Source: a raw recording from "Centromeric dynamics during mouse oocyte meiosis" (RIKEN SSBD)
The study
The collection holds confocal time-lapses of mouse oocytes in meiosis, on SUMO, PIAS ligases (enzymes that attach SUMO to proteins), Sgo2 and PP2A at centromeres, and on centromeric cohesion.

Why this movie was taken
It is one of several recordings of oocytes expressing mEGFP-PIAS1(dn), the dominant-negative C350S form of this SUMO ligase; others in the set express mEGFP-PIAS1. Left, fluorescence: green is the fusion, magenta is H2B-mCherry (chromosomes), as a maximum projection of 10 planes 2.7 µm apart, so depth is lost. Right, transmitted light, middle plane only. There are 105 frames about 9.46 min apart, 0 to 983.3 min, with no printed clock; the stage at the first frame is not recorded. The field is 30 µm, 0.094 µm per pixel. Two frames are missing and black. Whole-field jumps are probably microscope re-centring. Images are smoothed, gamma 0.8, with contrast fixed per channel for this movie alone, so a weak channel may show mostly background and brightness cannot be compared between movies. Bleaching is uncorrected. The recording was not chosen for what it shows and may be uneventful.

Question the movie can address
Where is the green fusion over time, and what do the chromosomes do in an oocyte expressing it?

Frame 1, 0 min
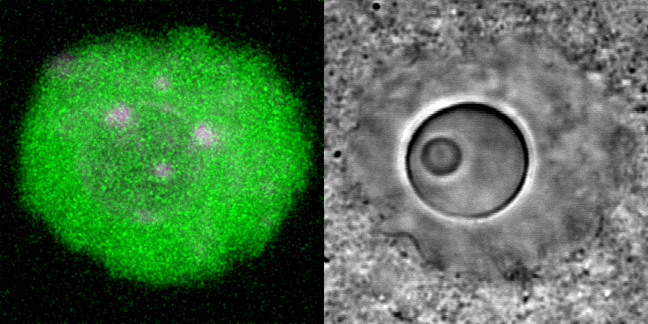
A mouse oocyte still in prophase I is being filmed here, with the view filled by its large nucleus, the germinal vesicle, rather than by the whole cell. In transmitted light, smooth nucleoplasm gives way to granular cytoplasm, and the sharply bounded sphere inside, about 11 µm across, is the nucleolus, with what looks like a vacuole within it. mEGFP-PIAS1(dn) fills the nucleoplasm and stops sharply at the same border, so import is working and the envelope is probably still intact. It thins over the nucleolus, suggesting exclusion, although projection adds nucleoplasm from above and below. H2B-mCherry marks a nearly complete chromatin rim around the nucleolus, with several bright clumps on or near it and paler chromatin spread beyond. This resembles the surrounded-nucleolus state, which in other work marks the mouse oocytes most able to support development (PMC10380668); individual bivalents cannot be resolved. The nuclear outline is somewhat scalloped, which could precede breakdown, but one frame cannot show that.

Normally, Cdk1 activation dissolves the envelope, bivalents condense and align on a spindle, and separase cleaves arm cohesin so that homologues part and a polar body forms. Sgo2-PP2A protects centromeric cohesin until meiosis II. PIAS1 promotes SUMO attachment to target proteins; the C350S mutant is expected to compete with the active ligases. The movie can test where this mutant goes once the nucleus opens, and whether chromosomes condense, align and segregate; without a control, it cannot by itself assign defects to the mutant.

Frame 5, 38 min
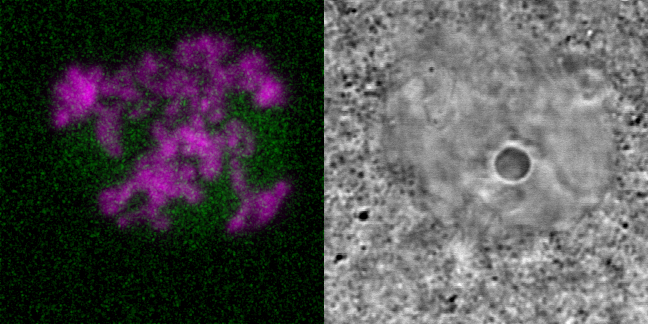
The oocyte has undergone germinal vesicle breakdown and resumed meiosis. Up to 28 min the nucleus still held mEGFP-PIAS1(dn), although its outline buckled into a deepening cleft on one side; by 38 min the sharp border is gone and the fusion has fallen to a faint haze between the chromosomes. The envelope therefore became permeable within one interval. The surrounding cytoplasm brightens clearly in that same interval, so the fusion has spread out of the nucleus; since an oocyte usually has more than twenty times the volume of its nucleus, dilution could explain most of the loss without degradation. No clear enrichment on chromosomes or centromeres is visible at this contrast.

The nucleolus, about 9 to 11 µm across until then, has become a sphere of roughly 3 µm, so it is probably dissolving, though a single plane may miss its widest part. A smooth, granule-free zone persists where organelles have yet to invade. H2B-mCherry now shows thick, tangled chromatin masses much more strongly, consistent with condensation, perhaps with added H2B loading. The bivalents are not yet separately resolved or aligned.

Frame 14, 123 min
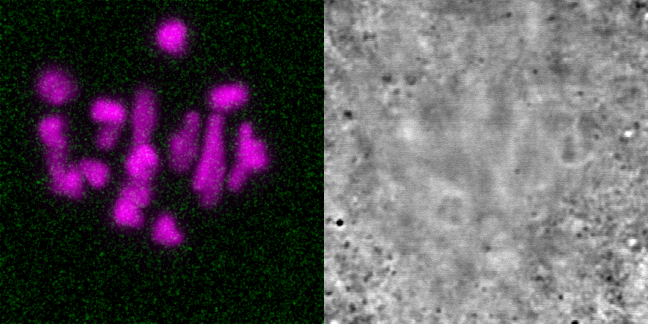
The oocyte has entered prometaphase, its chromatin resolving into separate bivalents. The tangle draws in sharply by 47 min, from about 24 by 19 µm to 18 by 15 µm, stays compact to 66 min, then loosens from 76 min and spreads back to about 21 µm as thick rods, knobs and a cross-like shape that suggests homologues joined at a chiasma. Fewer than the 20 expected bivalents can be counted, probably because of projection overlap. Several rods run roughly parallel from 95 min, which suggests tension along a forming spindle. In other mouse oocytes, microtubules gather the chromosomes and then push them out over the spindle surface, which would fit, but microtubules are unlabelled. The bivalents are not yet on a plate.

The nucleolar remnant shrinks further and is gone from this plane by 95 min, supporting dissolution. The smooth zone's border has blurred as granules mix in, though its centre stays clear.

The mEGFP-PIAS1(dn) haze is gone by 47 min, leaving an even, dilute pool that is still brighter than the cytoplasm was before breakdown. It shows no detectable chromosomal or centromeric enrichment, though a weak one could be hidden.

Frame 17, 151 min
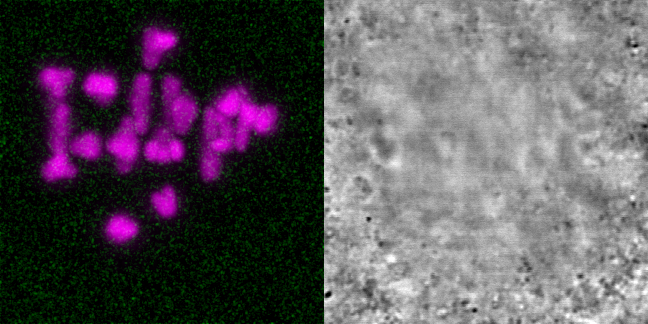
The bivalents are partly congressing, as most gather into a loose band about 22 µm wide and 9 to 10 µm deep. At 123 and 132 min neighbours trailed from the centre toward one side; by 142 min they have joined the band, leaving a gap beside the bivalents still outside it. At 151 min one remains on one side and two on the other, so there is no tight plate yet, less than two hours after envelope breakdown.

Rods about 5 µm long share an axis across the band, probably the spindle axis, with homologues stretched but held by chiasmata. The lone bivalent turns from compact to V-shaped, then stretched toward the band, suggesting unstable or unequal attachments, although rotation in projection could look similar. Shapes change every frame, fitting repeated attachment and correction.

Faint rings in transmitted light at 123 to 142 min coincide with a bivalent, so they are not a returning nucleolus. mEGFP-PIAS1(dn) remains a dilute cytoplasmic pool, not enriched on the bivalents.

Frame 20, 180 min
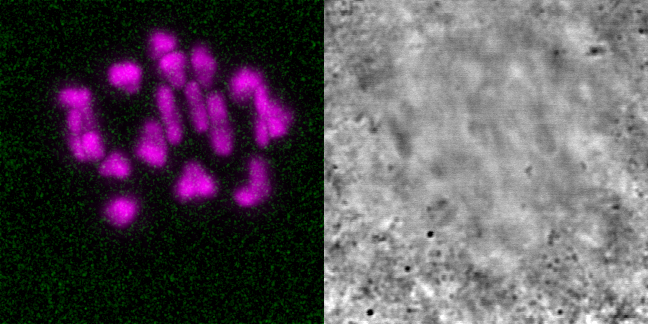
The bivalents remain in prometaphase, and the loose band of 151 min proves to be a passing arrangement rather than the start of a plate. By 180 min they are spread over about 22 by 18 µm, with members well to both sides of the band and a fairly open interior. One bivalent that had lagged moves in by 161 min and meets a band member, but from 170 min the apparent pair lies outside the band; projection cannot show whether they touch. Another stays out throughout.

Near the middle, three rods 5 to 6 µm long lie side by side by 180 min, all tilted the same way, which suggests biorientation on a shared axis that has turned slightly. Faint parallel streaks in the smooth zone at 170 min could be spindle fibres. The long dumbbell at the band's edge shortens from about 10 to 7 µm, perhaps as tension drops, two bivalents overlap more, or it tilts.

Mouse oocytes normally need hours to correct attachments, so this delay is not yet a defect. mEGFP-PIAS1(dn) still shows no chromosomal enrichment over its dilute cytoplasmic pool.

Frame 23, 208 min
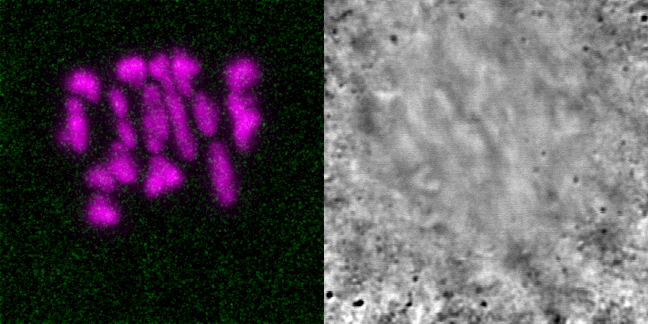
The bivalents are still correcting their positions in prometaphase, but more are now stretched along the shared axis. The apparent pair outside the band has parted by 189 min, so its members were not stably joined. One moves further out, extending the set to about 21 µm along the axis. By 208 min this outlier is back at the group's edge and the straggler on the opposite side has closed most of its gap, shortening the set to about 17 µm.

The bent bivalent straightens by 189 min and remains a rod about 6 µm long, although off centre. Near the middle, another becomes two lobes with a thin waist by 208 min, suggesting homologues pulled oppositely but still linked by a chiasma. Compact bivalents sit at both ends, probably nearer the poles or less stretched. With rods still between them, this is not anaphase. Similarly tilted streaks in the smooth zone support a spindle, though it is unlabelled. mEGFP-PIAS1(dn) stays dilute and unenriched on chromosomes.

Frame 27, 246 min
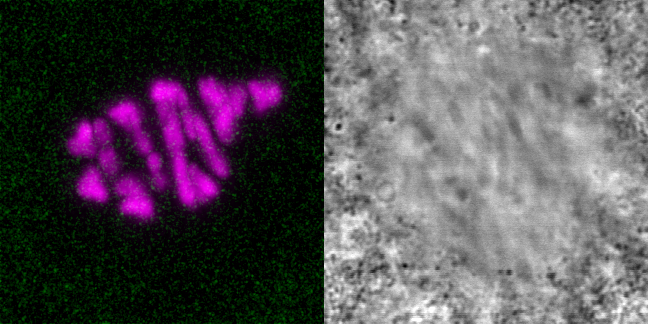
The bivalents draw closer to an equator, though they are still in prometaphase about 3.5 hours after envelope breakdown. At 217 min a compact bivalent lies beyond the group on one side, perhaps pulled toward a pole or newly visible in the projection. By 227 min it apparently overlaps a member of the group, and by 236 min none lies clearly outside on that side. The set shortens along the shared axis to about 12 µm by 246 min, while it spans about 20 µm across. The compact bivalent at one lateral edge now sits near the band's midline.

The stretched rods tilt further together, suggesting that the whole spindle is turning, and matching streaks in the smooth zone fit this. One apparent rod nearly 12 µm long is probably overlapping bivalents rather than separating homologues. Compact bivalents remain on both sides, so there is no tight plate and no sign of anaphase. mEGFP-PIAS1(dn) is faintly weaker among the chromosomes than in the cytoplasm around them, so it is present but not recruited.

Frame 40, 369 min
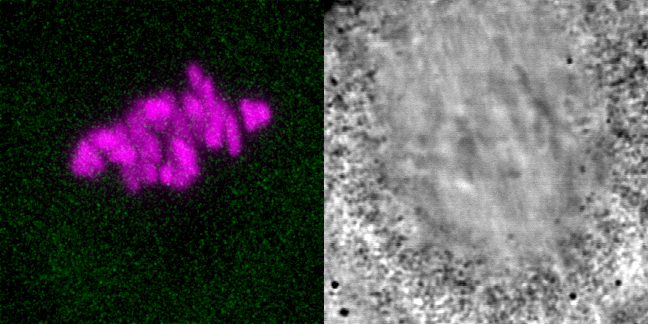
The oocyte has brought its bivalents close to the spindle equator, giving a fairly ordered metaphase-like plate about 5.5 hours after envelope breakdown. At 265 to 303 min, compact bivalents still lie on one side of the band. By 331 min only one is clearly separate there, and by 350 min it has apparently joined, leaving a band about 18 µm wide and 9 to 10 µm deep. Many bivalents now lie side by side as parallel rods, consistent with biorientation, with homologues held by chiasmata against opposing pulls. Alignment is not yet tight: at 369 min a thin rod projects from one face, and a compact bivalent stays at the lateral edge.

The band and its rods swing together, levelling by 331 to 350 min and tilting back by 369 min. Streaks in the smooth zone turn with them, suggesting that the whole spindle rotates. Granules bound this zone more clearly, probably because the spindle excludes organelles.

No homologues separate, and mEGFP-PIAS1(dn) shows no clear chromosomal or centromeric pool.

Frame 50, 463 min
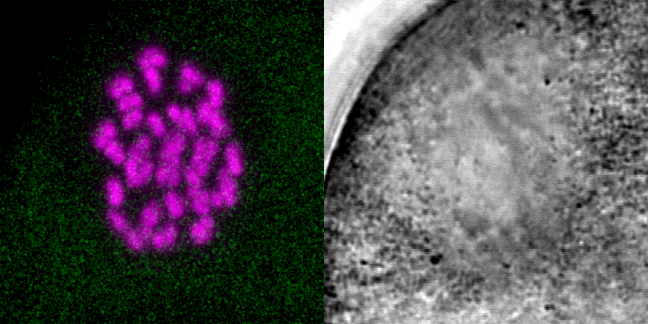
The oocyte's spindle comes close to the cortex and its chromosome arrangement opens up, probably because the spindle tips toward the viewing axis. Until 416 min the plate stays edge-on, its bivalents parallel rods about as stretched as before. From 425 min the set deepens, and by 463 min it is a 14 by 19 µm disc of small pieces. Spindle streaks fade and the smooth zone rounds up, as expected near end-on. Early anaphase could contribute as much: the beaded strings at 444 min and roughly 30 pieces at 463 min might include separating homologues. No two sets have parted, and total H2B-mCherry signal has not dropped, so all the chromosomes still seem to be in view.

The cell edge closes from about 13 µm from the nearest chromosomes at 388 min to 10 µm at 416 min and 4 to 5 µm from 425 min. Spindle migration, known to depend on actin, would fit, though the oocyte may also have rolled.

The cytoplasm is clearly brighter than the space outside the cell, and brighter than it was before the nucleus opened. Most of this is therefore probably diluted mEGFP-PIAS1(dn) rather than autofluorescence; it is weaker in the spindle zone and not enriched on chromosomes.

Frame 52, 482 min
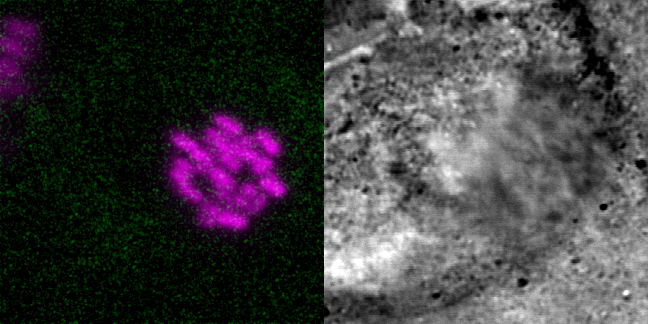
The oocyte has very probably gone through anaphase I, separating its homologues about 7.5 hours after envelope breakdown. At 473 min the H2B-mCherry disc resolves into about 20 short rods, some 2.5 to 3 µm long, with fainter pieces at one edge, and the total H2B signal in view drops to about 60% of its value one frame earlier. That fits one set of dyads seen nearly end-on, with its partner set mostly outside the stack. By 482 min a compact set about 11 µm across sits some 12 µm from a dimmer second mass cut by the field edge. The speed favours separase cleaving arm cohesin.

The dimmer mass is probably the polar-body set, but it cannot be counted, so equal segregation is untested. New lines in transmitted light could be a furrow; re-centring and rotation prevent confirming abscission. No chromatin bridge is visible, and mEGFP-PIAS1(dn) stays diffuse. The mutant therefore has not prevented homologue separation here, although its effective dose is unknown.

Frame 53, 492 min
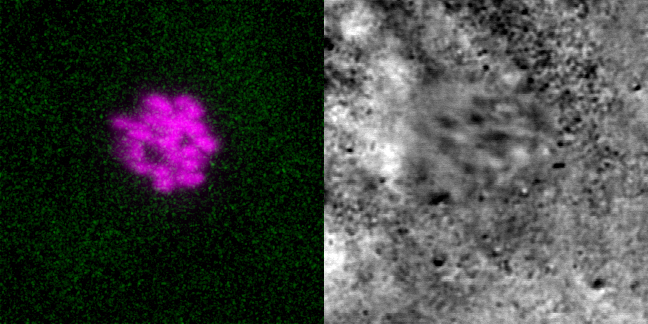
The retained set of dyads packs more tightly, as expected in late anaphase or telophase I when chromosomes gather at a spindle pole. The set shrinks from about 11 µm to roughly 10 by 9 µm, and rods that were separately visible at 482 min now merge. The same two gaps persist at the lower left and right of the set, and one thin arm still sticks out at its edge. This is therefore the same group in nearly the same arrangement, not a reshuffled one. A slight tilt could also increase overlap in projection.

The partner set has left the view, probably through re-centring as the retained set shifted about 6 µm toward it, so its fate and the furrow cannot be followed here. Short dark streaks in the smooth zone now coincide with the dyads, so they are probably chromosomes in the middle plane. H2B-mCherry shows no lagging dyad or bridge in view, and mEGFP-PIAS1(dn) stays diffuse.

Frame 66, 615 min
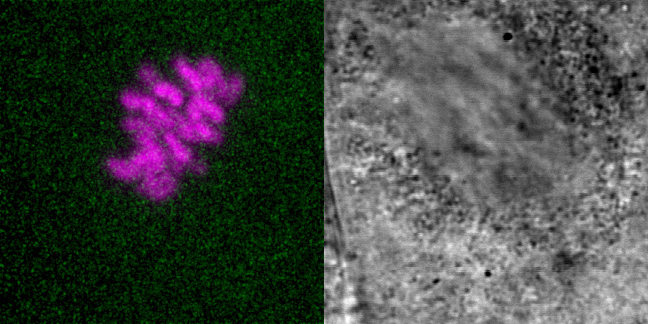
The oocyte passes from telophase I straight into meiosis II and builds a new spindle, without visibly rebuilding a nucleus. The retained dyads stay clumped at about 9 to 10 µm until 529 min, then spread to about 19 by 12 µm by 548 min, and 23 µm long by 558 min, as separate, still condensed rods: prometaphase II. No bounded nucleus appears and mEGFP-PIAS1(dn) does not re-concentrate, as expected when renewed Cdk1 activity skips interphase.

Parallel streaks run through an elongated, granule-free zone by 577 min, and by 596 min the chromosomes form a band about 14 by 7 µm across it. Congression thus takes under an hour, against some 5.5 hours in meiosis I; about 70 min is typical for meiosis II in other mouse oocytes (PMC6680117). The roughly 5 µm rods along the spindle axis suggest bioriented sisters still joined at centromeres, so centromeric cohesion probably survived. By 615 min the band is looser and many pieces look shorter, about 3 µm; tilt, lost tension or early sister separation could explain this.

Total H2B signal stays well below its pre-anaphase level, so a partner set that rejoined is unlikely, though no polar body is in view. The mEGFP-PIAS1(dn) signal brightens evenly around and over the chromosomes, by roughly half since 492 min, perhaps from continued synthesis, or from the chromosomes lying at a different depth. None gathers on them.

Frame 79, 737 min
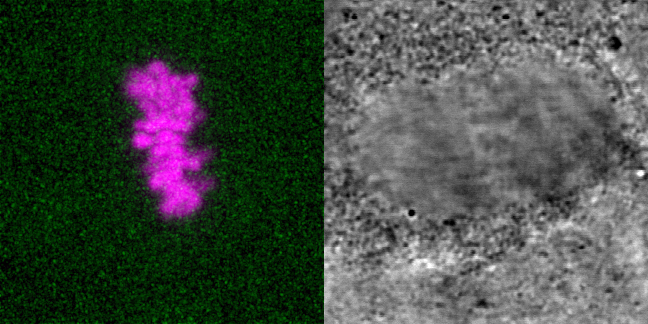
The oocyte's meiosis II chromosomes partly loosen from their band and tighten again, ending in a compact metaphase-II-like plate. The band closes to about 7 µm deep by 633 min, then loosens to about 8 µm by 652 min and 10 µm by 662 min, with short rods displaced to both sides. From 681 to 728 min it stays 8 to 9 µm deep, with partial midline gaps and longer tracks across them that could be overlapping chromosomes. By 737 min it has tightened to about 6 by 14 µm.

This recovery argues against anaphase II. The granule-free spindle zone, which turns with the band, keeps a long profile of about 23 µm, so end-on tilt alone probably cannot explain the loosening. Arms splaying along the spindle axis, small dyad movements or attachments still being corrected could each do so; without labelled centromeres these cannot be separated. Some 3 to 4 µm rods could be compact dyads or prematurely separated sisters; later alignment does not prove that cohesion survived.

A mature MII oocyte normally arrests here, with Emi2 restraining APC/C, but sustained arrest is not yet shown. The diffuse mEGFP-PIAS1(dn) signal keeps rising slightly, with no centromeric or chromosomal pool.

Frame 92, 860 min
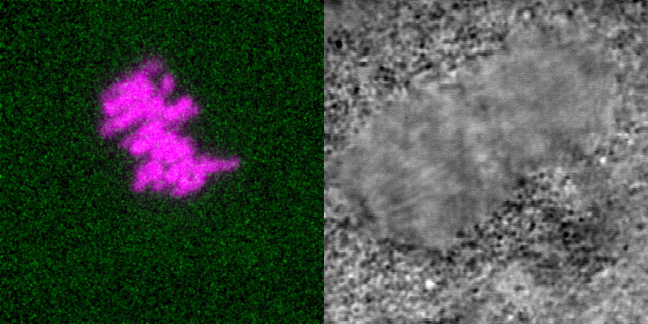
The oocyte holds its chromosomes at the meiosis II equator for another two hours, consistent with a metaphase-II arrest, though a restless one. The plate loosens mildly from about 6 to 9 µm deep by 775 min, then returns to roughly 7 µm by 860 min. No chromosome reaches a pole and no two sets part, so the recovery again argues against anaphase II. In arrested eggs Emi2 keeps APC/C inactive; that would fit, but is not tested here.

Thin arms repeatedly project along the spindle axis, one by about 4 µm at 860 min. They are probably long chromosome arms pushed outward while their centromeres stay near the equator, but a slipping dyad or a separated sister cannot be excluded.

The granule-free zone stays about 24 to 27 µm long and turns some 20° with the plate, mostly between 775 and 794 min, so the whole spindle rotates. At 756 min a dark curved edge lies beside one pole; it may be the cell surface. mEGFP-PIAS1(dn) stays diffuse.

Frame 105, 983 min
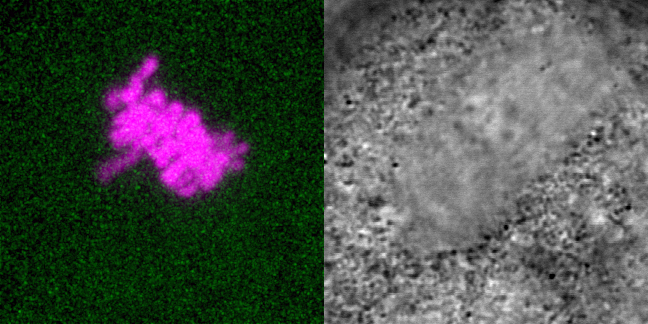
The oocyte keeps its chromosomes at the meiosis II equator to the end of the recording, four hours after the plate tightened at 737 min, which strengthens the case for metaphase-II arrest. The main band is about 7 µm deep and 13 to 15 µm wide at 983 min. No two sets part, so APC/C has probably stayed restrained.

The arrest remains restless. Projections appear and retract on both faces, but at 964 and 983 min two about 4 to 5 µm long point toward opposite poles. They are probably arms pushed poleward, although the paler one could be a slipping dyad or a separated sister.

The plate and granule-free zone turn together by another 20° or so, so the whole spindle rotates. A dark edge from 945 min may be the cell surface near one pole.

mEGFP-PIAS1(dn) remains diffuse: it was clearly enriched only in the germinal vesicle. Its cytoplasmic signal is now about twice as strong as at the end of meiosis I, so the bare chromosomes do not simply reflect loss of the protein. This oocyte completed homologue separation, most likely, and reached meiosis II; whether the mutant caused the restless alignment needs controls.

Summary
A mouse oocyte resumes meiosis by opening its nucleus, sorting bivalents on a spindle and separating homologues while keeping sister centromeres joined for meiosis II. This oocyte held mEGFP-PIAS1(dn) in its germinal vesicle until 28 min, and the envelope became permeable by 38 min. The nucleolar remnant left the imaged plane by 95 min. Bivalents resolved by 123 min, gathered into a loose band at 151 min, scattered by 180 min, and formed a fairly ordered plate by about 350 to 369 min. Homologues very probably separated at 473 to 482 min, about 7.5 hours after breakdown, when the H2B signal in view fell to about 60%. Without visibly rebuilding a nucleus, the oocyte spread its retained chromosomes by 548 min and banded them by 596 min. Alignment then loosened and recovered, giving a compact plate at 737 min that stayed near the equator until 983 min, consistent with metaphase-II arrest. Spindle fibres, APC/C, separase and cohesin are unlabelled, so their roles come from other work.

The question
The movie answers this partly. It shows clearly that mEGFP-PIAS1(dn) is nucleoplasmic and thinner over the nucleolus (0 to 28 min), becomes a haze at 38 min, and from 47 min is an even, dilute pool brighter than the cytoplasm was before breakdown. This diffuse signal roughly doubles between 492 and 983 min, perhaps by continued synthesis. No chromosomal or centromeric enrichment is detectable after breakdown; a weak one could be hidden. The chromosomes condense, align (369 min), very probably separate as homologues (473 to 482 min), and align again in meiosis II (737 to 983 min). The polar-body set left view, so abscission and equal segregation are untested. One movie of unknown dose cannot attribute any behaviour to the mutant.

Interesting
1. The mutant stays off the meiosis II chromosomes although its cytoplasmic signal rises. Two other mutant recordings look the same, whereas two mEGFP-PIAS1 recordings show bright foci on the chromosomes in meiosis II. The contrast is clear within each movie; that ligase activity is needed for this recruitment is a guess. Matched doses, SUMO staining and other ligase-dead or SUMO-binding mutants would test it.

2. Meiosis II alignment loosened and recovered: a 7 µm band at 633 min reached about 10 µm at 662 min and 6 µm by 737 min, and projections 4 to 5 µm long point toward opposite poles at 983 min. Splayed arms, attachment correction or weakened sister cohesion are possible. I am fairly sure of the loosening, but not of its cause, and mutant or wild-type sister recordings show plates at least as loose, so it need not be a mutant effect. Labelled centromeres, Rec8 and microtubules, with uninjected oocytes, would test it.

3. A granule-free zone outlived the nuclear envelope (38 min), and a similar zone later surrounded the spindle. Nuclear remnants may delay organelle entry before the spindle takes over exclusion. Persistence is fairly clear, though from a single plane; the handover is a guess. Organelle, membrane and microtubule markers, with nocodazole, would test it.

